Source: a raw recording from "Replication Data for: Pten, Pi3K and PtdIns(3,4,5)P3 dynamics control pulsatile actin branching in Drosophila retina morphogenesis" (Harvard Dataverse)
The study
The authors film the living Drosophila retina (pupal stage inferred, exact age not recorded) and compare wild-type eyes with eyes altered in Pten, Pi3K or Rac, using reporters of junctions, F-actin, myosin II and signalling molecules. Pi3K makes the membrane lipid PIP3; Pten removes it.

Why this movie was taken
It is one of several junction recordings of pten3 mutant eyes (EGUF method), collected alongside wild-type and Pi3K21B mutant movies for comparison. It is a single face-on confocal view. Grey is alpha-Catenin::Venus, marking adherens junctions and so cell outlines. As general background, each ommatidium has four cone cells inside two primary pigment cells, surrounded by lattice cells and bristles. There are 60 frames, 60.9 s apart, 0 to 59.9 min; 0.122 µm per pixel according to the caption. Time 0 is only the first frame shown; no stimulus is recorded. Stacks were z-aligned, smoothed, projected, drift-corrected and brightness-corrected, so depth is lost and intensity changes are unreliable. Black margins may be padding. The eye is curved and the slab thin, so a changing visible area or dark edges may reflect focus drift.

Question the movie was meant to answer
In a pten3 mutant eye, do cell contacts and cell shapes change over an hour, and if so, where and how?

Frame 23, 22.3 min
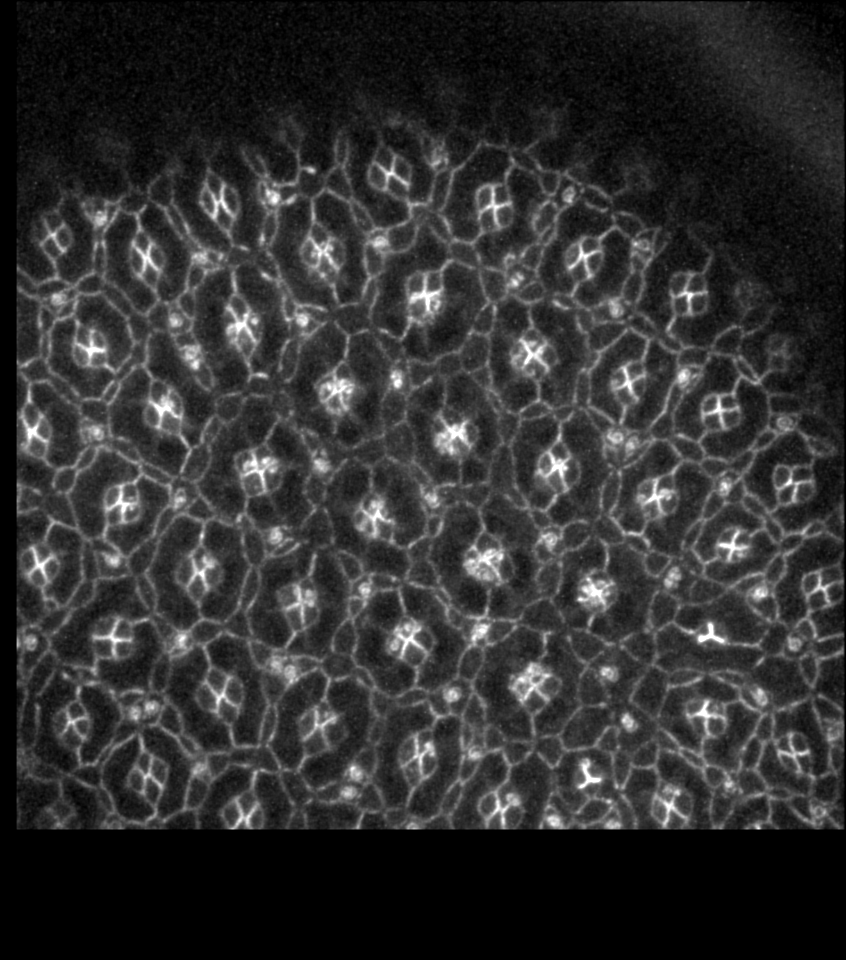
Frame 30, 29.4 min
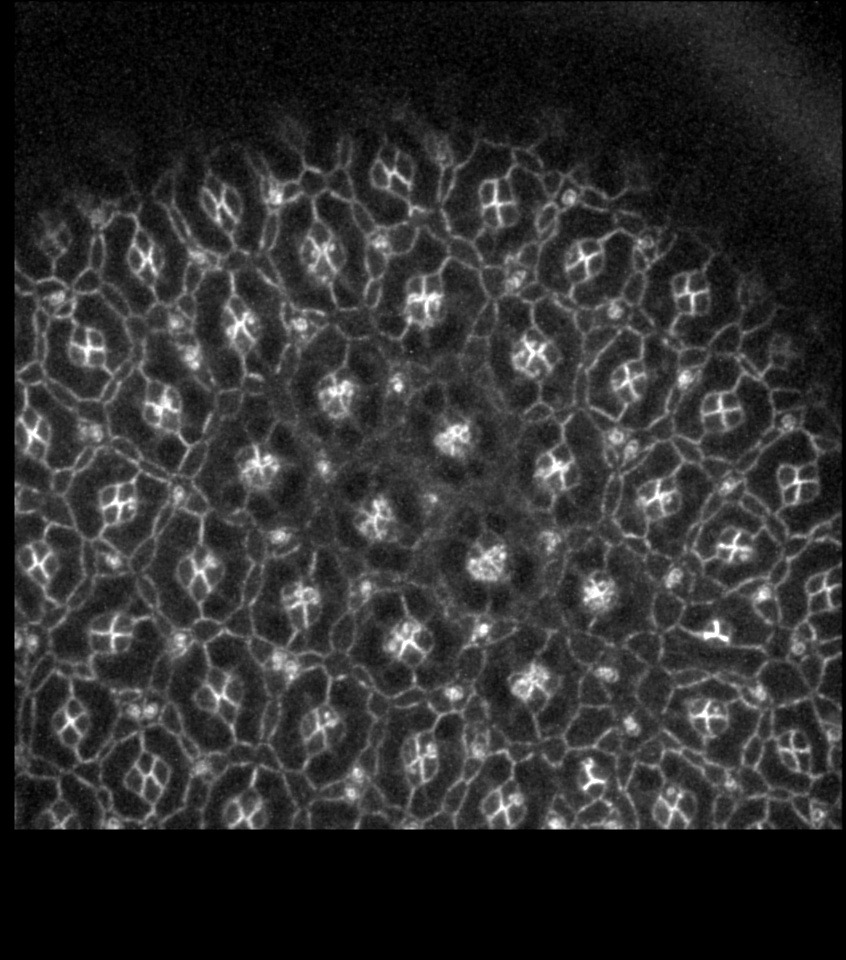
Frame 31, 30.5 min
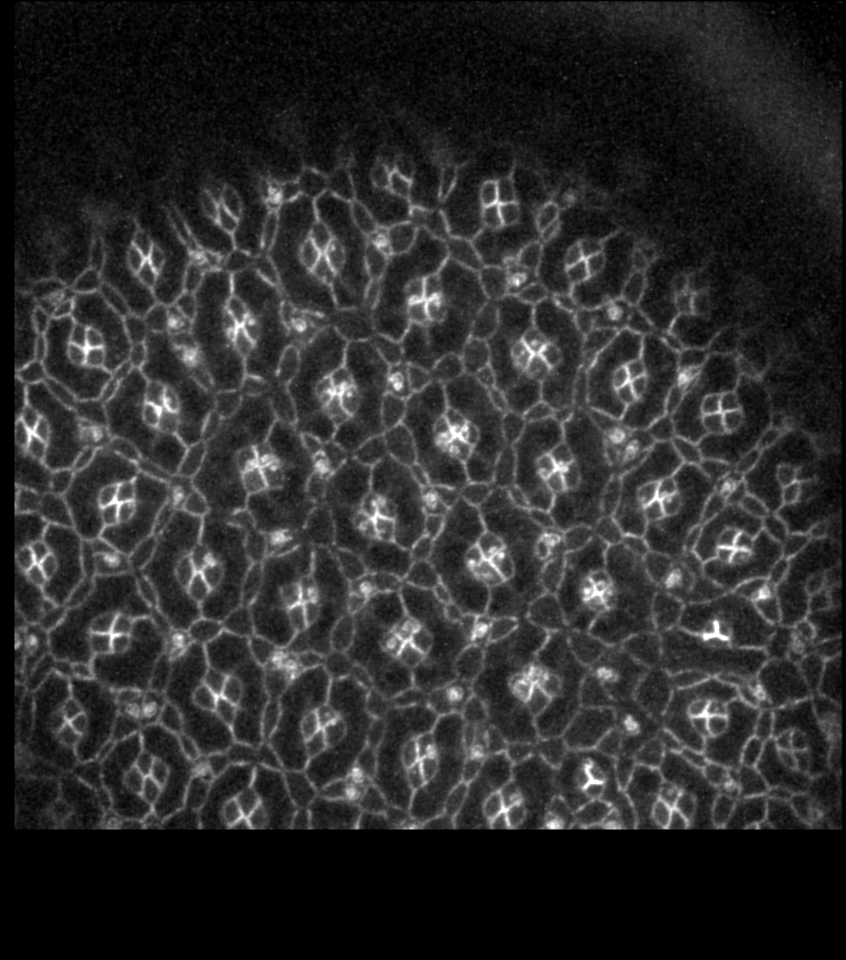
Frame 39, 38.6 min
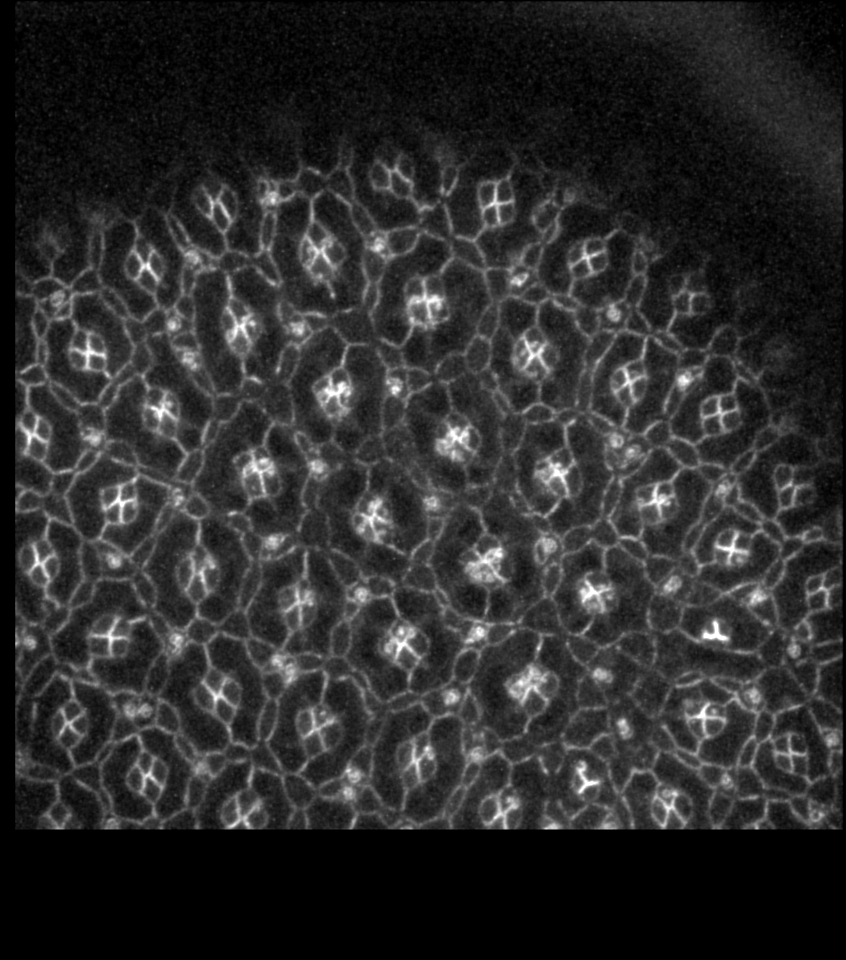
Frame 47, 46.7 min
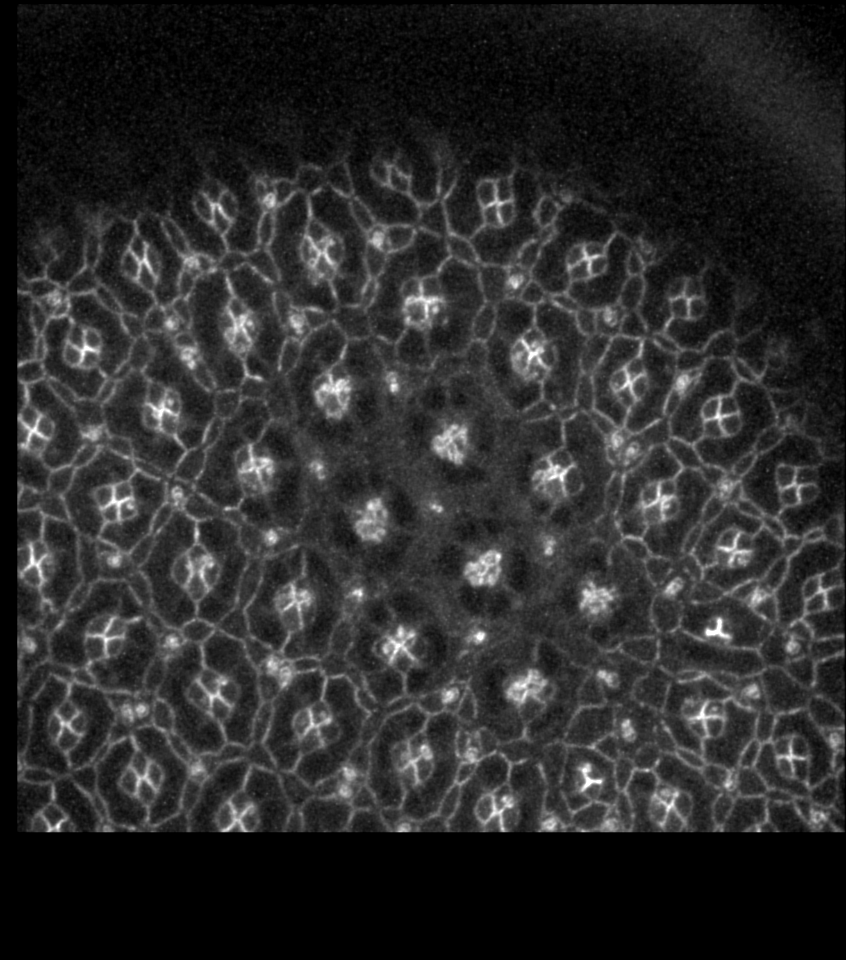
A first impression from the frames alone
One lattice site collapses, reopens through different cells, then narrows again. According to the notes, the thin cell converges from about 18 min, leaves a gap by about 28 min, and is replaced from 38.6 min by the cells above and below, which meet by 45-47 min. The site then narrows again by 55-57 min. A simple reversible edge pulse would restore the same contact, whereas here new neighbours occupy the place. Repeated narrowing at one site suggests locally persistent contractility or weak edge re-expansion that acts on whichever cells sit there. The sequence was observed; the mechanical explanation is inference.

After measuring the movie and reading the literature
Thin eye cell's outline fades; neighbouring outlines close in
At one spot in one Pten-mutant fly eye, the outline of a thin cell fades, leaves an unlabelled gap for about 15 minutes, and is followed by outlines from above and below that meet and then pinch to a point, but a flat movie cannot show whether the cell really left.

The deciding test cannot be run: whether the thin cell persists above or below the imaged layer needs a z-stack, and only a smoothed projection exists. What follows concerns one site in one pten3 eye.

Lattice cells in the fly pupal eye are slender and sit between the primary pigment cells of neighbouring ommatidia. The first reader proposed that one such place collapsed, reopened through different cells and narrowed again, perhaps through locally persistent contractility.

The visible sequence is there. Beside the lower three-armed core, two parallel junction lines outline a thin cell for about 15 minutes and merge into a blur by about 21 min. From about 27 to 43 min up to 23 of 29 image rows contain no junction ridge, against 0-5 before; ridge strength nears cell-interior background while the edges just above and below stay sharp. The upper tip advances, and at about 44-48 min upper and lower outlines join in a neck about 1.5-2 um wide. From about 55 min it pinches to an X.

Clean cell replacement is not shown. Beside the gap the edges end freely, no junction appears between the two primary cells, and no clear cross-junction marks the new neck; a nearby lattice boundary also fades and returns. In a continuous epithelium (general knowledge) this means some junctions were outside the slab or too weak to see. A same-row control edge also weakened by up to half and recovered. The gap spans sharp and blurred states of the central lattice, so whole-field focus is not the sole cause, but projection of a thin slab over a local dip could have produced the gap. That the original cell left, and which cells meet, is inferred.

Repetition is weak: two unlike events at one place. The final pinch also appears at two wild-type sites and one site in another pten3 movie, so it is not evidence of a Pten defect. The full sequence was found in 0 of 3 other movies inspected, but that search was too poor to claim absence.

Best explanation (about 45%): a narrowing lattice cell shrank or sank its apical outline, neighbours advanced, and the new contact fluctuated normally. Depth or label loss with the cell still present is nearly as likely (about 40%). Contractility and any role of Pten are untested.

The source paper was not available and the dataset record does not mention the event. Apical shrinkage before lattice cell removal (PMC2895643) and reversible contact fluctuation (PMC5703647) are known. Only this single, ambiguous time course is left as new.

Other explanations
1. Local depth or label loss only, thin cell still present outside the slab (about 40%). For: free-ending edges, nearby boundary that fades and returns, same-row control edge that dims and recovers, thin slab on a curved eye. Against: adjacent edges stay strong; gap spans both global focus states; a different outline returns, one neck rather than two lines.
2. Programmed elimination of a surplus lattice cell (about 10%). For: small apical profile predicts interommatidial cell death in print (PMC2895643). Against: no fragment or death marker; age unknown. Not testable here.
3. Locally persistent contractility or failed re-expansion due to Pten loss (about 5%). For: fits the genotype. Against: n = 1 site, two unlike events, no myosin or actin channel, and the pinch is seen in wild type.
4. Whole-field focus change, drift or margin padding as sole cause: not supported.

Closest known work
Nearest opened: PMC2895643 (passages read), fly pupal eye. Same tissue and cell type: lattice cells jostle in live imaging and reduced apical profile predicts their death. Differs: mainly simulation, no Pten, no gap-then-closure time course.
PMC5703647 (passages read), fly notum. Same: contacts shrink to a vertex and exchange neighbours reversibly through random length fluctuations. Differs: notum, no unlabelled gap, no Pten.
PMC8180261 (abstract only, not opened): slow cone cell neighbour exchange over about 10 h.
What is left as new: only the time course at one site, namely loss of a lattice cell's outline, about 15 min without a visible junction, then closure from both ends. The pinching is not new.

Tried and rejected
Whole-field focus loss as sole cause (r = -0.22 with central sharpness). Drift or margin padding (local registration). A pulse of one unchanged outline (what returns is a single neck). Automatic search for similar gaps: swamped by edge motion and not validated on this site, so used only to choose places to inspect. Pi3K21B registration failed.

